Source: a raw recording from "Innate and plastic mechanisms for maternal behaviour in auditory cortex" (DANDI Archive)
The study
The authors image calcium in excitatory or inhibitory neurons of the auditory cortex of female mice while playing pure tones, recorded pup distress calls, or calls morphed in tempo. They ask how much of the cortex's sensitivity to pup calls is innate, and how experience with pups and oxytocin shape it.

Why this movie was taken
It is one of many recordings made to follow virgin females before and during co-housing with a mother and litter (naive baseline, 24 h before first retrieval, first retrieval, 24 h after), with retrieval tested every 12 h. This one is mouse NV25 (C57BL/6) at first retrieval, when she had just begun to retrieve pups, during pure tones in half-octave steps. Tone times are not stored. In vivo two-photon imaging, one grey panel: a calcium indicator (type not recorded) in inhibitory neurons; a cell brightens as calcium rises with firing. The clip shows raw frames 1136-1369 of 1450, at about 3.9 frames per second, 0 to 59.14 s of clip time. A centred running mean of 3 frames (0.8 s) and slight spatial smoothing blur fast changes. Contrast is fixed; motion and bleaching are not corrected; orientation may be rotated or mirrored; scale not recorded. The clip was not chosen for its content and may be uneventful.

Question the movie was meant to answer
Do inhibitory neurons in the auditory cortex change in brightness while tones are played, and if so which cells, when and how strongly?

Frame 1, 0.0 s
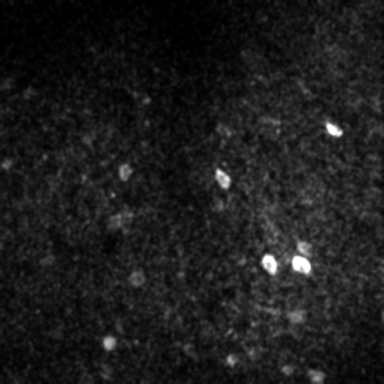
These are inhibitory neurons in the auditory cortex of a living female mouse that has just begun retrieving pups. They make up a minority of cortical cells, so labelled cell bodies lie scattered, while the unlabelled excitatory neurons around them stay dark. When an inhibitory neuron fires, voltage-gated channels admit calcium and its indicator brightens; calcium then clears more slowly than the spikes themselves. In other work, tones drive these cells through thalamic and local excitatory input, and the GABA they release limits the strength and timing of neighbouring responses. The experiment asks which cells respond to tones at this stage of maternal experience.

At this moment four cell bodies stand out: a neighbouring pair, a third nearer the middle of the field and a fourth farther off. A dimmer cell abuts one of the pair, and a dozen or so faint ones are scattered beyond. One of the pair and the middle cell have a paler centre, consistent with indicator largely excluded from the nucleus. The brightest may be firing, but high expression or good focus could look the same, and because they reach the display ceiling, further rises could be hidden. Only change over time can separate activity from baseline.

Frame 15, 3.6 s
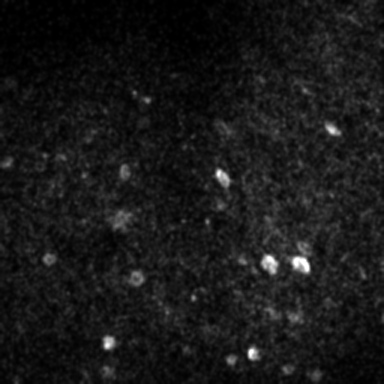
The inhibitory neurons are changing partly together and partly on separate schedules. Near 1.0-1.3 s the fine processes around the bright pair brighten across much of the field and then fade by 2 s. The middle cell bursts in the same moment: much of its body reaches the display ceiling by 1.5 s, a thin process shows below it, and both fade over the next second, consistent with spikes followed by clearance. An input shared by many cells, such as a tone or arousal, could drive both, although a slight focus shift could also reveal processes.

Other cells follow their own course. A small cell far below, on the side opposite the pair, peaks near 0.8 s and declines slowly. A previously faint cell far below the pair begins to brighten at about 1.8 s and keeps rising to 3.6 s, probably because repeated spikes add calcium faster than it is cleared. The far cell loses about 40% of its signal, so part of its initial brightness was probably calcium left from earlier firing, while the pair dims only slightly. A ring-shaped cell on the opposite side comes and goes, probably with brief firing. These opposite trends argue against one uniform brightness change, but without tone times none can be called sound-evoked.

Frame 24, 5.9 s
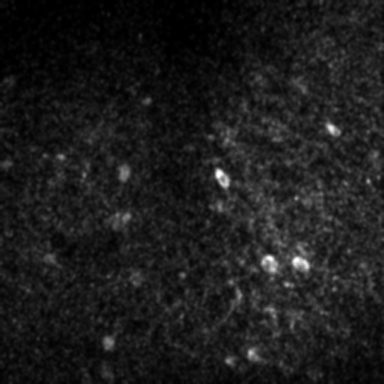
The dendrites and axons of many inhibitory neurons are probably beginning to load with calcium together. From 3.6 to about 5.6 s the cell bodies mostly hold or decline slowly, with the pair losing roughly a fifth of its signal as calcium clears. Then, within one or two frame steps, the fine mesh of processes around and below the pair lights up, a thin branching process appears, and the signal between cell bodies rises by about a quarter. The middle cell brightens in the same step, as it did with the mesh near 1.3 s.

Some cell bodies lose contrast meanwhile: the pair slightly, the ring-shaped cells on the opposite side and the small cells farthest below more clearly. A small shift in depth could bring new processes into view and dull cell bodies. But such a shift should exchange structures, dimming about as many as it reveals, whereas here much more brightens than fades and the pair keeps its place and outlines. Shared input, from a tone or a change in arousal, is therefore the better explanation, perhaps with slight movement added.

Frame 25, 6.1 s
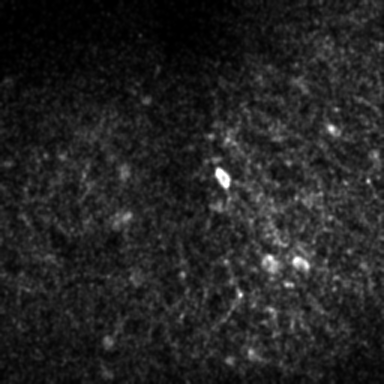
The middle inhibitory neuron fires strongly while processes load with calcium across the field. Within one frame step its body rises to the display ceiling and keeps its place and spindle shape, while the process below it reappears, as it did near 1.3 s. Firing that loads both body and dendrite would produce this, and its pale nucleus shrinks as the bright rim saturates.

The signal between cell bodies is now about 1.6 times its resting level, on both sides of the field. The pair's total brightness barely changes; the inner member looks blurred largely because a bright process now lies against it, and the dim touching cell sinks into the brighter surroundings. Loss of contrast alone is therefore weak evidence for movement. The small cells far below and the far cell do fade, which could mean a pause in firing, inhibition from neighbours or a slight focus shift. In other work, neuropil signals from labelled interneurons mainly sum the firing of many arbors [PMC6338468], so this mesh probably reports collective activity, much of it from cells whose bodies lie outside this plane.

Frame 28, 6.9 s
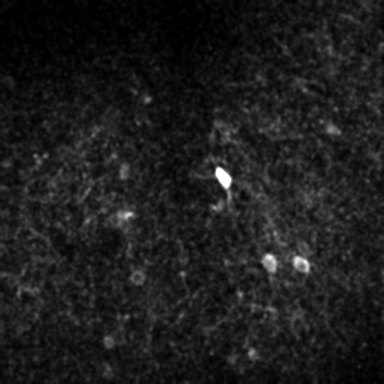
The shared calcium rise in the processes peaks and starts to clear, while the middle inhibitory neuron stays loaded. The signal between cell bodies reaches nearly 1.8 times its resting level at 6.4 s and falls to 1.3 times by 6.9 s, with the mesh and the branching process fading together. The middle cell's whole body reaches the ceiling by 6.4 s and stays there, and the process below it stays prominent as its surroundings dim. Sustained firing that loads soma and proximal dendrite explains this; the lost nuclear contrast is probably saturation, which also hides whether calcium is still rising.

This peak comes about 5.1 s after the one near 1.3 s. Other tone recordings in this study, from this mouse and others, show field-wide rises at the same point of a 5.1 s cycle, while a morphed-call recording from this mouse shows no such rhythm. Probably tones are delivered on that cycle and this one excited much of the network. Pure tones can also trigger whisker and body twitches [PMC13326863], so a tone-evoked movement may add to what is seen. The far cell dims further, on its own course.

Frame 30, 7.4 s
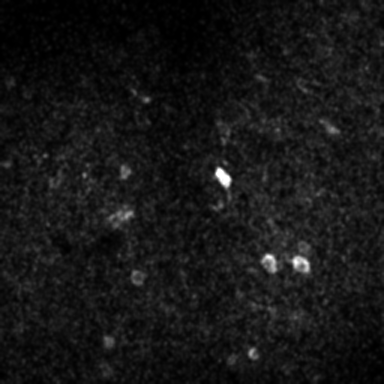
The middle inhibitory neuron is still loaded with calcium after the processes around it have cleared. By 7.4 s the signal between cell bodies is back at its resting level, while much of the middle cell's body remains at the display ceiling. That order fits calcium handling: thin dendrites and axons have more membrane for their volume, and in other interneurons their signals decay faster than those of the soma [PMC6338468]. The process below the middle cell weakens on the same schedule, so it need not have left focus.

The pair show bright rims around paler nuclei again, and the dim cell touching one of them has reappeared, partly because the bright background around them has gone. A small cell far below is also visible as a ring. The middle cell's saturated area shrinks, which suggests that its firing is slowing and somatic clearance is beginning. The far cell and the small cell on the side opposite the pair stay dim well after the mesh has faded, so their decline reflects their own activity better than a shift that came and went with the mesh.

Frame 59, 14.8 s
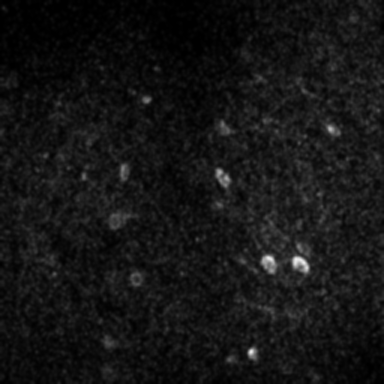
The middle inhibitory neuron is clearing its calcium after the burst, while a different set of cells fires. Its body drops below the display ceiling by 8.7 s, is near its earlier resting level by 10.0 s, and by 14.8 s its nucleus is again distinct. The pair hold steady meanwhile, which supports a real calcium transient.

At 9.5-10.0 s a group of cells brightens together: the small cell far below, on the side opposite the pair, reaches the ceiling at about five times its level two seconds earlier, the small cell beside the one below the pair roughly quadruples, and the far cell and a ring-shaped cell on the opposite side rise sharply. Most are fading by 12 s and the opposite-side cell is nearly back to baseline by 13.6 s. The pair and the middle cell do not join, and the mesh of processes brightens only slightly, so a focus shift explains this poorly. It begins about 3 s after the mesh's peak, so it may be a delayed network response, a separate arousal event or chance. Near 11.5 s, one 5.1 s interval after that peak, the mesh stays quiet, so if a tone came then it did not excite this plane.

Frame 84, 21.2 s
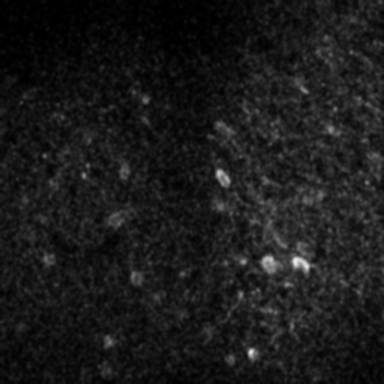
Few inhibitory neurons show strong new firing until the shared signal in the processes begins to return at the end. The pair and the middle cell stay near earlier levels, and the far cell remains dim after its burst. The small cell below the pair is the exception: it brightens near 18.4 s and eases again, probably with brief firing. Near 16.6 s, where the 5.1 s cycle would place a tone, neither the mesh nor the middle cell responds.

Processes emerge first beyond the far cell at 20.2 s, then around and below the pair by 21.2 s, with the same branching process as in the earlier event. The pair keep their compact outlines, although the outer member looks more like a crescent and the background around them is brighter. The moment falls close to three 5.1 s intervals after the peak at 6.4 s, so another shared, probably tone-driven calcium rise is the best explanation, with slight movement possible. The middle cell still has a pale nucleus and has not yet risen, but the event is only starting.

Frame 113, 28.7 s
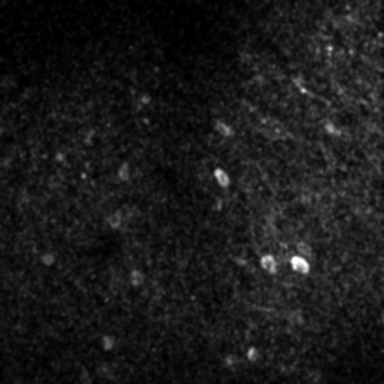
The shared calcium rise peaks at 21.8 s, and the middle inhibitory neuron responds with it, though less than in its first burst. Its body brightens about 1.7-fold, part of it touches the display ceiling, and it returns to baseline by 22.8 s; its nucleus stays visible, so the load was smaller. The mesh and branching process peak and fade on the same timing while the pair keep their normal outlines, which argues against displacement. The peak comes three 5.1 s intervals after that at 6.4 s, as expected for tones that differ in how well they drive this site.

A weaker rise at 25.1-25.3 s, with the middle cell up about 1.4-fold, falls off that cycle and may be spontaneous or arousal-related. Real movement looks different: near 26.1 s the pair's outlines distort and the tissue slips slightly, yet the mesh barely brightens. The far cell brightens at that time, so focus may contribute there. The small opposite-side cell and a ring-shaped cell beyond it rise at about 27 s. The outer cell of the pair is brighter at 28.7 s while its partner is not, which could be new firing or a fuller section through its soma.

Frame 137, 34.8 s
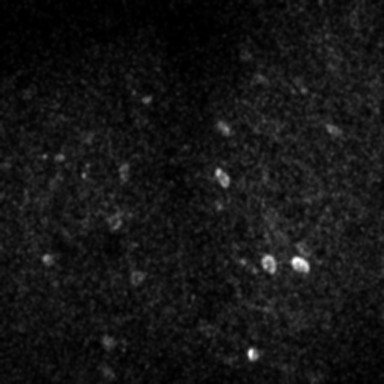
One inhibitory neuron, the small cell far below the pair, is probably firing repeatedly. It brightens by 29.7 s, eases, then rises again by 32.8 s and stays bright to 34.8 s. Calcium would build this way if new spikes arrived before the earlier load had cleared. Its compact shape barely changes and the pair stay well defined, so a depth shift explains this poorly.

Other cells follow different schedules. The outer member of the pair holds a raised plateau until about 34 s and then eases, while the inner member changes little; slow firing or a slightly different section through its soma could explain this. An elongated cell on the opposite side brightens at 32.8 s and is fading a second later, consistent with a brief burst, and a ring-shaped cell near that edge of the field brightens only by 34.5 s. The far cell stays raised until about 31.7 s, then drops, probably clearing calcium, although focus may contribute.

The mesh of processes rises only faintly near 31.5-32 s, where the 5.1 s cycle would place a tone, and the middle cell keeps its pale nucleus with little change. A tone then, if there was one, was a poor stimulus here, and the staggered changes in other cells suggest separate drive.

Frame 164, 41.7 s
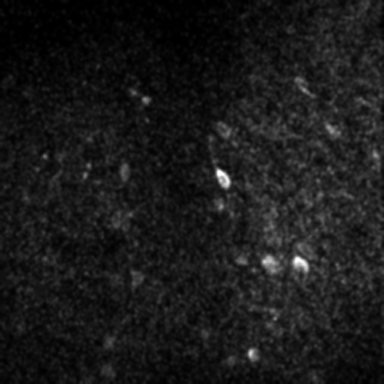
The small inhibitory neuron far below the pair stops its run of firing and clears its calcium. It is still bright at 35.8 s, falls by 37.1 s and is faint by 38.4-39.4 s, while the pair keep their outlines, so this decline is probably real rather than displacement. As it fades, a ring-shaped cell near the opposite edge brightens at 38.7 s and falls within a second or so, a separate brief burst. The small cell below the pair brightens again by 41.7 s.

The middle neuron changes little until 41.5 s, then its rim rises about 1.7-fold by 41.7 s and a thin process, probably a dendrite, appears from the end opposite the one seen earlier. A burst filling soma and dendrite would do this. The surrounding mesh is only starting to brighten, so this time the cell body leads or matches the processes. The timing is just short of four 5.1 s intervals after the 21.8 s peak, as for another tone-driven event. The inner cell of the pair blurs at the same moment, so slight movement may accompany it.

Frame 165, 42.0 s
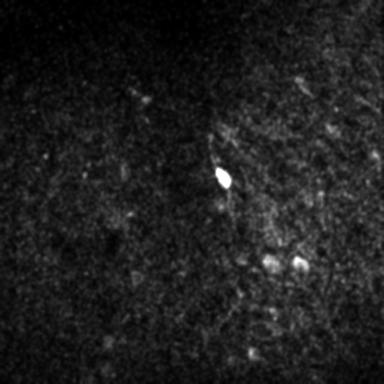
The middle inhibitory neuron has probably fired a second strong burst, together with a shared calcium rise in the surrounding processes. In one frame step its whole body reaches the display ceiling and its pale nucleus disappears, so its signal is at least 2.4 times that at 41.5 s. The process below the body reappears while the one at its opposite end remains visible, as expected if calcium rises in dendrites on both sides of the soma. That spindle shape with opposed processes suits a bipolar cell, a form typical of VIP neurons in auditory cortex [PMC4460767], though other types can look similar.

The signal between cell bodies is about 1.4 times its resting level, and the mesh and branching process below the pair emerge again. The inner cell of the pair loses its clear outline and the dim touching cell is hard to separate from its surroundings, partly through the brighter background and perhaps through a small shift. Because the event falls on the 5.1 s cycle, a tone is now the leading candidate for its cause, acting directly or through a movement or arousal response that the tone sets off.

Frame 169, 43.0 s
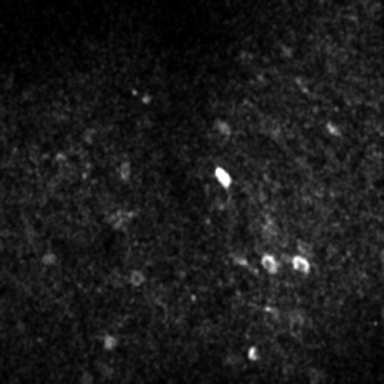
The middle inhibitory neuron stays loaded with calcium as the processes around it clear, repeating the order of the first burst. The shared signal peaks at 42.2 s and falls close to rest by 43.0 s, while most of the middle cell's body remains at the display ceiling. Fast clearance in thin processes and slower clearance in the soma would produce this. The process at the cell's upper end disappears by 42.8 s and the lower one weakens later, which fits clearance but could include refocusing. The pair regain bright rims around paler nuclei and the touching cell reappears as the background falls.

Three field-wide events have now each peaked on the 5.1 s cycle, at 6.4, 21.8 and 42.2 s, and the middle cell rose in every one. That makes a tone the likelier trigger than unprompted movement, although a twitch set off by the tone could still contribute.

The small cell on the side opposite the pair now climbs to about twice its level before the event, and a faint cell beside the pair also brightens. They exceed their earlier levels, so calcium explains this better than a simple return to focus; the small cell below the pair only recovers its earlier brightness.

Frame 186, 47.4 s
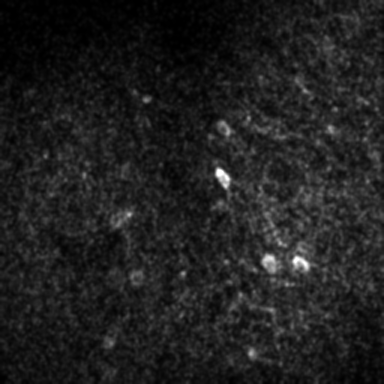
The middle inhibitory neuron clears the calcium from its second burst, then begins to brighten again as another shared rise sweeps the processes. Its body drops below the display ceiling by 43.8 s, when its nucleus starts to show, and reaches a low at 46.6 s. The pair keep compact outlines, so clearance explains this decline well.

While it clears, other cells peak. The small cell on the side opposite the pair and a faint cell beside the pair are brightest at 43.5-44.0 s, at about three and two times their levels before the burst, and the far cell and the small cell below the pair are also raised. They follow the 42.2 s peak by a second or two, so this may be a delayed response, perhaps as inhibition of these cells lifts, though that is a guess.

By 47.4 s the signal between cell bodies is about 1.4 times rest, 5.1 s after the previous peak. The pair's outlines barely change this time, so the mesh does not need a depth shift to appear. The middle cell's rim and lower process brighten in the same step while its nucleus remains partly visible, so a weaker burst is probably starting.

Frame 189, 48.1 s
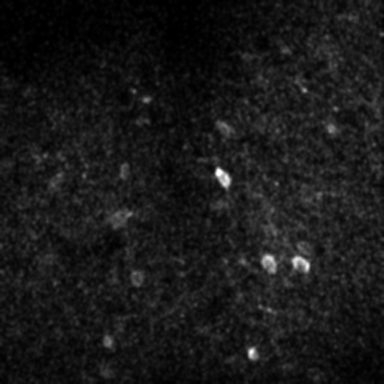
The middle inhibitory neuron fires a weaker burst this time. Its signal reaches about 1.7 times its earlier low at 47.6-47.9 s, with only part of the body at the display ceiling, and is falling by 48.1 s as its pale nucleus becomes clearer and the process below it fades. It is therefore a graded responder: the event at 21.8 s produced a similar rise, while those at 6.4 and 42.2 s filled the whole body.

The shared signal in the processes peaks at about 47.4-47.6 s and is almost back to rest by 48.1 s, again on the 5.1 s cycle and with the pair's outlines little changed. Tones of different frequency would be expected to drive this site to different degrees, which could explain the grading, although the mouse's arousal or movement on each trial could do the same. A cell just above the middle neuron rises and fades with the mesh, so it probably shares the input. The small cell far below the pair brightens markedly as the mesh fades; brightness that falls selectively in stable tissue would favour firing.

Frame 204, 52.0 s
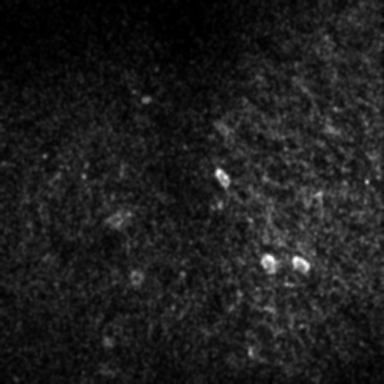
The small inhibitory neuron far below the pair has probably finished another brief bout of firing and is clearing its calcium. It remains bright at 48.6 s, dims by 49.4 s and is faint from 50.2 s, while the pair and the dim cell touching its outer member keep their outlines. A fall this selective suggests that calcium, and not focus alone, supported the peak at 48.1 s.

The middle neuron eases down with its nucleus visible and reaches baseline by about 51.5 s, completing the clearance of its weaker burst. The pair's outer member and the touching cell are modestly brighter near 50-51 s and then ease, perhaps with slow firing.

By 52.0 s the mesh of processes returns around and below the pair, with the signal between cell bodies about a third above rest, and the middle cell has begun to rise. This is nearly 5.1 s after the last peak, so another tone-driven rise is probably starting. The pair stay compact, while the touching cell and the far cell become harder to pick out of the brighter surroundings.

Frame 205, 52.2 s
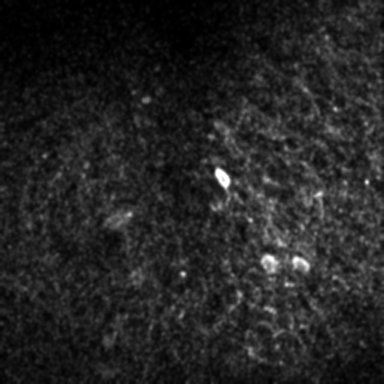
The middle inhibitory neuron is firing another strong burst as the surrounding processes load with calcium. In one frame step most of its body reaches the display ceiling, leaving only a small trace of its pale nucleus, and the process below it reappears, probably a dendrite.

The signal between cell bodies jumps to about 1.7 times rest in the same step, across both sides of the field, and curved processes emerge below the pair. The pair's shapes remain recognisable, while its outer member looks thinner and the ring-shaped cell on the opposite side sinks into the brighter background. A small shift could contribute to that, but it would not by itself raise the whole field. Each of the earlier events of this kind brought a rise in the middle cell, large at 6.4 and 42.2 s and smaller at 21.8 and 47.4 s, and all of these peaks fall on the 5.1 s cycle. A tone acting on the local network is the simplest cause, either directly or through the arousal or movement it provokes.

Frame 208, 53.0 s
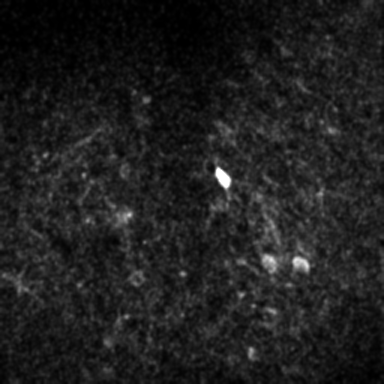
The middle inhibitory neuron holds its calcium load as the shared signal begins to clear. Its whole body is at the display ceiling by 52.5 s, with the last trace of its nucleus gone, and most of it remains there at 53.0 s. The signal between cell bodies peaks at 52.5 s, at nearly 1.9 times rest, the strongest of these events, and has fallen to about 1.4 times by 53.0 s. As before, thin processes clear ahead of the soma, and the process below the cell weakens with them.

The peak comes 5.1 s after the previous one, so the tone interpretation holds. The inner member of the pair is dimmer and less sharply outlined at this peak and has not yet recovered, which suggests some movement in this event as well; a tone-evoked twitch could produce it. Near the opposite edge a branching structure emerges from 52.5 s and a straight process sharpens higher up. They could be dendrites or axons filling with calcium or tissue brought into focus, and the movie cannot tell which.

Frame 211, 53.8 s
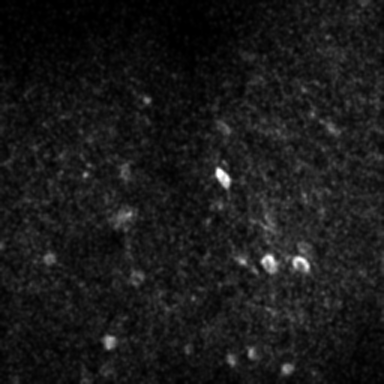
The middle inhibitory neuron keeps most of its calcium load after the processes have cleared, and its decline now begins. Much of its body stays at or near the display ceiling through 53.5 s, when the signal between cell bodies is almost back to rest and the pair have normal bright rims; by 53.8 s only a small part is saturated and the process below it is faint. Somatic calcium outlasting the shared signal again favours firing.

Several other inhibitory neurons brighten together from about 53.3 s. The small cell on the side opposite the pair, two small cells near the one below the pair, a ring-shaped cell near the opposite edge and a faint cell beside the pair reach roughly three or more times their levels just before the event. They overshoot those levels in tissue where the pair look normal, so shared firing explains this better than a return to focus. Some of the same cells rose a second or two after the 42.2 s event. They may be recruited late, or released when inhibition lifts, after the middle cell's burst; either is a guess, and the small cell below the pair takes little part at first.

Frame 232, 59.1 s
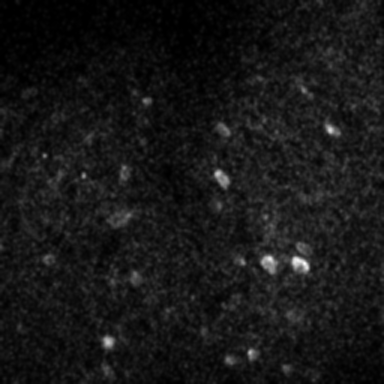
The middle inhibitory neuron clears calcium from its burst. Its nucleus begins to show by 54.8 s and the body dims further by 55.6 s, while the pair and touching cell keep their outlines. A modest rise at 57.3 s coincides with a weak brightening of the processes, sharpest near the far cell, close to the next point on the 5.1 s cycle; a weak tone response or a few spikes could explain it.

The small cell far below, on the side opposite the pair, fades by 55.6 s without the pair losing definition, then brightens again near 56.5 and 58.1 s, probably with renewed firing. The far cell rises at 56.3 s and stays raised to the end, possibly through activity, though its changing outline leaves focus a contributor.

Over the clip, the processes and the middle cell rise together in events that fall on a 5.1 s cycle, while other cells follow later or on separate schedules. Tones are the probable trigger of the shared events, but their times and frequencies are not recorded, and movement or arousal set off by a tone could contribute.

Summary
Inhibitory neurons are a scattered minority in auditory cortex that release GABA to restrain their neighbours. Firing admits calcium and brightens their indicator; clearance then dims it more slowly. Here two kinds of activity appear. In the first, fine processes across the field brighten together for about a second, to 1.4-1.9 times rest, peaking near 1.3, 6.4, 21.8, 42.2, 47.4 and 52.5 s. The middle neuron rises each time: its whole body saturates at 6.4, 42.2 and 52.5 s, much of it at 1.5 s, and it rises about 1.7-fold at 21.8 and 47.8 s. The processes clear before its soma does. In the second, other cells fire on their own schedules or as a later group: the small cell on the side opposite the pair, with several others, peaks near 10.0, 43.8 and 54.0 s, and the small cell below the pair fires from about 29.7 to 35.8 s and again near 48.1 s. The pair stay bright, declining over the first seconds, with only a modest plateau in the outer member at about 28-34 s.

The mesh events are not explained by depth shifts alone. Far more tissue brightens than dims, the pair keep normal outlines at 21.8 and 47.4 s, and when the tissue did slip, at 26.1 s, the mesh barely changed. Slight movement may accompany the largest events.

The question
Probably yes, for the middle neuron and the network of processes. Tone times are missing, but the shared peaks fall on a cycle of 20 frames (5.1 s), and the middle neuron's signal is locked to it. Another tone recording from this mouse and one from a second mouse have strong field-wide rises at the same point of the cycle, and one from a third mouse weak ones; a morphed-call recording from this mouse has no such rhythm. So tones were probably played about every 5.1 s. Not every cycle evokes a response (11.5 and 16.6 s are silent; 32.0, 37.1 and 57.6 s weak), as expected if frequencies differ in effectiveness. The middle neuron at least doubles in its strongest responses, with saturation hiding the true peaks. No other cell body tested was clearly locked to the cycle. Which tone produced which response cannot be told.

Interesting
1. The middle neuron and the processes respond together and in a graded way. Direct auditory drive or a twitch and arousal triggered by the tone [PMC13326863] could do this, and small axial shifts can add to signals in thin processes [PMC7318612]. Fairly sure of the tone link, unsure of the route. Test with logged tones, pupil and whisker video, and a calcium-independent reference label.

2. A group including the small opposite-side cell dims or stays quiet during the largest events and brightens 1.5-3.5 s later. Inhibition followed by release is one possibility, and the middle cell's bipolar shape is typical of VIP neurons [PMC4460767], which in other work often inhibit other interneurons. Low confidence, from a few events. Test by averaging over all tones after motion correction, and by later staining for VIP and somatostatin.

3. The pair stay bright without large transients. They may fire steadily, express more indicator, or be untuned to these tones. Unsure which. Test with lower-gain imaging and targeted electrical recording.

